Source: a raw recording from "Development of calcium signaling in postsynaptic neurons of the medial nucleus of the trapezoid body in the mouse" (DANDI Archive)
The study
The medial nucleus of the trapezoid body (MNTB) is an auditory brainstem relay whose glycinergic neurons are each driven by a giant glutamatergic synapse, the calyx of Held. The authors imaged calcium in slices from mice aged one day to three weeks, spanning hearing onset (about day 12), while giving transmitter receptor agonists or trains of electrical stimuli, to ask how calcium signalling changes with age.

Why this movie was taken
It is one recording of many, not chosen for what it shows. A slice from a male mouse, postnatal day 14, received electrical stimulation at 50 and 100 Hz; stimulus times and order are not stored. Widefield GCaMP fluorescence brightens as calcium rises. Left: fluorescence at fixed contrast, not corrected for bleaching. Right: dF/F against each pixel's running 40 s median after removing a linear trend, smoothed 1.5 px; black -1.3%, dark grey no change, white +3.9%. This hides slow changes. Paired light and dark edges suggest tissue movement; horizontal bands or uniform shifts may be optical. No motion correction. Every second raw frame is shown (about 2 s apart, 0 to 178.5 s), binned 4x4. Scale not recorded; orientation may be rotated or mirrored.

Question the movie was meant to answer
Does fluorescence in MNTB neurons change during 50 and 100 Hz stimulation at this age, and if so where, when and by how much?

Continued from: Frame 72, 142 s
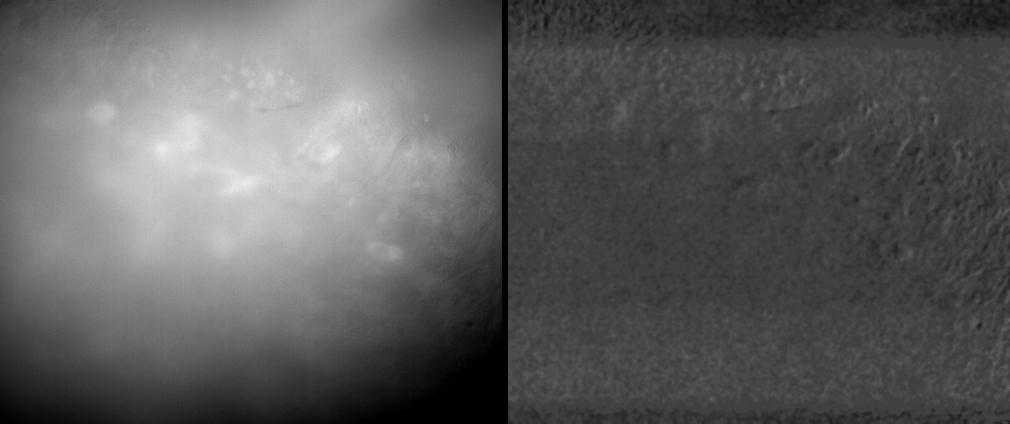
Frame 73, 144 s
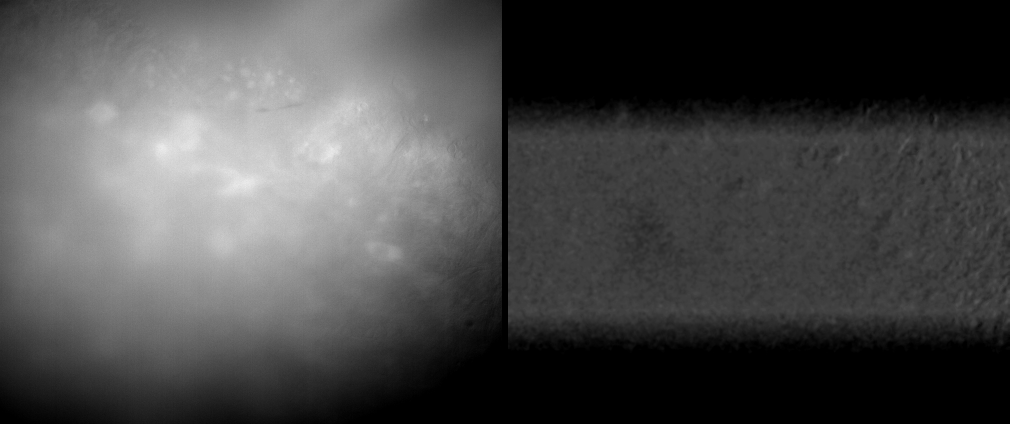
The MNTB neurons show no convincing new calcium rise or fall at 144 s. In dF/F a broad, soft-edged patch in the haze of neuropil and out-of-focus cells, between the brightest soma and the blurred round body, turns slightly darker than its surroundings. The fluorescence there does not fall, however: compared with neighbouring tissue it stays level within about 0.1% from 136 to 144 s. The dark patch therefore probably comes from a change in the running baseline, not from calcium being cleared out of a deep cell.

The faint patches by the rounded cell at the nucleus edge and the bright soma cluster persist weakly, while the small dark spots on the brightest soma and elongated body remain. This unchanged mixture favours a lasting small displacement over calcium entering and being cleared. The isolated oval cell shows no separate rise.

Both margins plunge in straight bands across cells and sparse tissue, probably optically, and would hide modest responses there.

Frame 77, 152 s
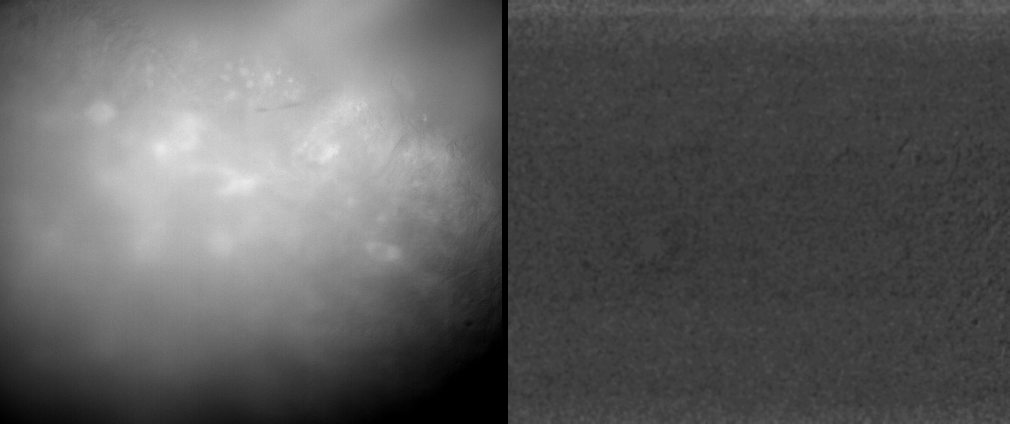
One deep MNTB neuron, or a small out-of-focus group, abruptly raises its calcium at 152 s, in the haze beside the blurred round body. Relative to neighbouring tissue, its fluorescence is level through 150 s and then climbs by about half a percent within one 2 s sample, as a soft, round, soma-sized patch. The patch overlaps the 46 s site and lies within about half a soma's width of the 124 s one, so the same cell, or close neighbours, may be active again. The true change inside the cell is probably larger, because out-of-focus light dilutes it.

The dark, increasingly compact dF/F patch there through 150 s has no matching fall in raw fluorescence. A running median that looks ahead as well as back would produce it before a lasting rise.

A train driving that cell's calyx could open calcium channels, or the cell could have fired on its own. A focus change is less likely, since the slice barely moves and the blurred round body beside it does not brighten. Persistence would strengthen the case. The other bright somata, including the isolated oval cell, show no separate rise. The margins recover by 146 s across cells and sparse tissue alike, probably optically.

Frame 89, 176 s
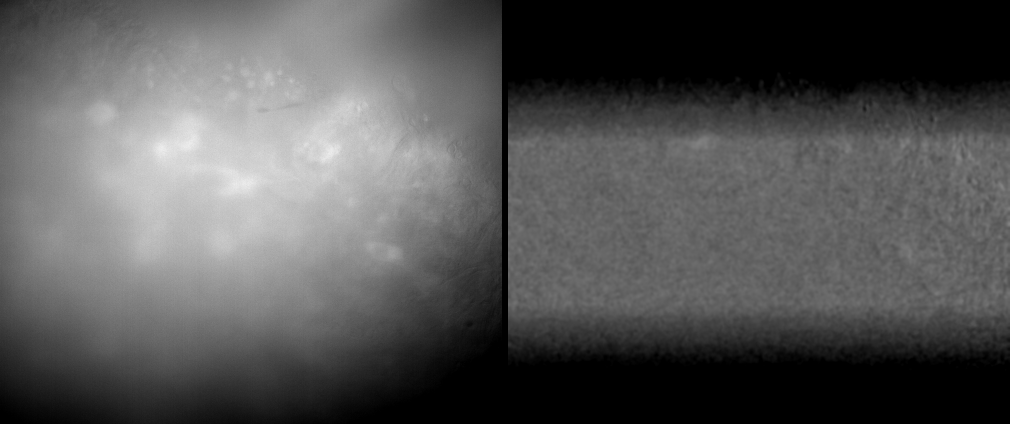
Two MNTB sites now hold raised calcium. The deep cell beside the blurred round body climbs to about 0.7 to 0.9% above its earlier level by 154 s and stays there through 176 s, with no decay. Its fading in dF/F by 160 s only means that the running median has absorbed a sustained rise, so it has not cleared its calcium. Sustained spiking, continued release from stores or failing extrusion could hold it up; unlike the short rises seen earlier, it does not fit a single burst followed by clearance.

A second site, over the soma next to the brightest soma in the cluster, brightens slowly from about 156 s and then steps up by roughly 0.4% at 170 s, remaining raised at 176 s. The step falls within one sample, while the slice shifts hardly at all, and has no clear dark partner, so calcium entering during spiking fits better than displacement. The spot is narrower than a whole soma, so part of a cell or a small overlying process may be responsible. Calyceal drive and spontaneous firing cannot be told apart.

The brightest soma itself does not follow. The gradual mid-field lift and the sudden margin collapse at 176 s span cells and sparse tissue alike, so they are probably optical.

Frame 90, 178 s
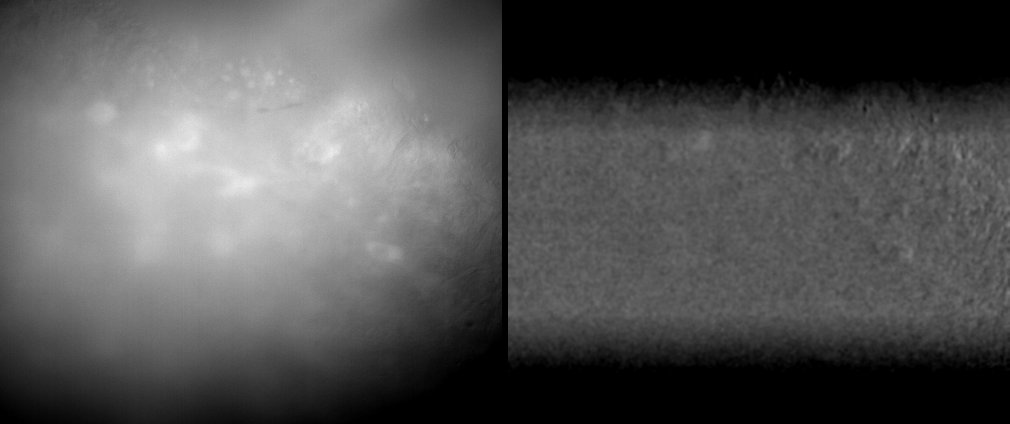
Both late sites still hold raised calcium at 178 s. The deep MNTB cell beside the blurred round body remains at its plateau, roughly 26 s after its abrupt rise, and the spot on the soma next to the brightest soma is essentially unchanged from 176 s while the surrounding mid-field dims. Continued spiking, slow extrusion or calcium overload in an unhealthy cell could maintain them; the recording ends before any recovery. Light-dark edges strengthen in the speckled cluster and fibrous tissue, and a sliver brightens beside the isolated oval cell, so a little movement continues, but it does not account for two round, stationary patches.

The mid-field dimming and still-dark margins span cells and sparse tissue alike, so they are probably optical. Overall, the movie shows a few small local rises: brief ones at 46, 64 to 68 and 124 s, with near-simultaneous activity at two sites at 124 s, and two that persist to the end. None is shared across many visible somata. Without stimulus times, neither a response to 50 or 100 Hz trains nor synaptic failure can be established; small or brief calcium transients could have been missed.

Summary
MNTB principal neurons are glycinergic relay cells, each usually driven by one calyx of Held. Known from other work, calyceal glutamate triggers spikes, spikes open calcium channels, and buffers, pumps and mitochondria then remove the calcium. Around hearing onset, brief spikes and shrinking NMDA currents probably limit entry per spike.

Here most visible somata, including the isolated oval cell, kept their outlines and relative brightness without a distinct calcium rise. Brief, soma-sized rises of about 0.2 to 0.4% appeared in deep haze beside the blurred round body (44 to 46 s, and 124 to 126 s at or next to the same place) and at the edge of the speckled cluster (64 to 68 s, and again at 124 s). Two later rises lasted: the deep site stepped up at 152 s to a plateau of about 0.7 to 0.9%, and a spot on the soma beside the brightest one stepped up at 170 s by about 0.4%; both held to the end. The banded swings, and the fall in fluorescence from about 92 to 120 s while the slice slid sideways, spanned cells and sparse tissue together, so they are probably optical or mechanical, not calcium.

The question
This movie answers the question only in part. I saw no strong rise shared across MNTB somata. The best candidate for a stimulus response is 124 s, when two distant sites rose together. In another recording from this mouse, a broad rise of about 1% occurs at nearly the same point on the raw frame count, and a younger mouse's recording shows rises about 60 s apart, close to the spacing of the two rises at the cluster edge (66 and 124 s). If the protocol was the same, trains may have recruited these cells, but stimulus times are missing and 50 Hz cannot be told from 100 Hz. The 46, 152 and 170 s rises fit that schedule poorly and may be spontaneous. Level stretches at 76 to 82 s make a large, lasting response unlikely then. Optical swings, dimming and 2 s sampling could hide small or brief responses, so absence of response elsewhere is not established.

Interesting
1. The deep site rose briefly at 46 s and then, at 152 s, jumped to a plateau that did not decay for 26 s. The cell may have lost its ability to extrude calcium, or fired continuously. Confidence that local fluorescence rose is high; that calcium caused it, moderate. Two-photon imaging with a calcium-insensitive reference dye, tetrodotoxin and a viability dye would test this.

2. The deep site and the cluster edge rose alone at 46 and 66 s but together at 124 s. A train may have recruited both calyces, with the earlier events spontaneous or differently recruited. Confidence is low to moderate. Time-stamped trains, then AMPA and NMDA receptor blockers, would separate these.

3. The spot beside the brightest soma stepped up at 170 s while that soma did not follow, and it is narrower than a soma. One cell's compartment or process may have filled with calcium on its own. Confidence is low to moderate. Confocal sections through the pair, with paired recording, would decide.

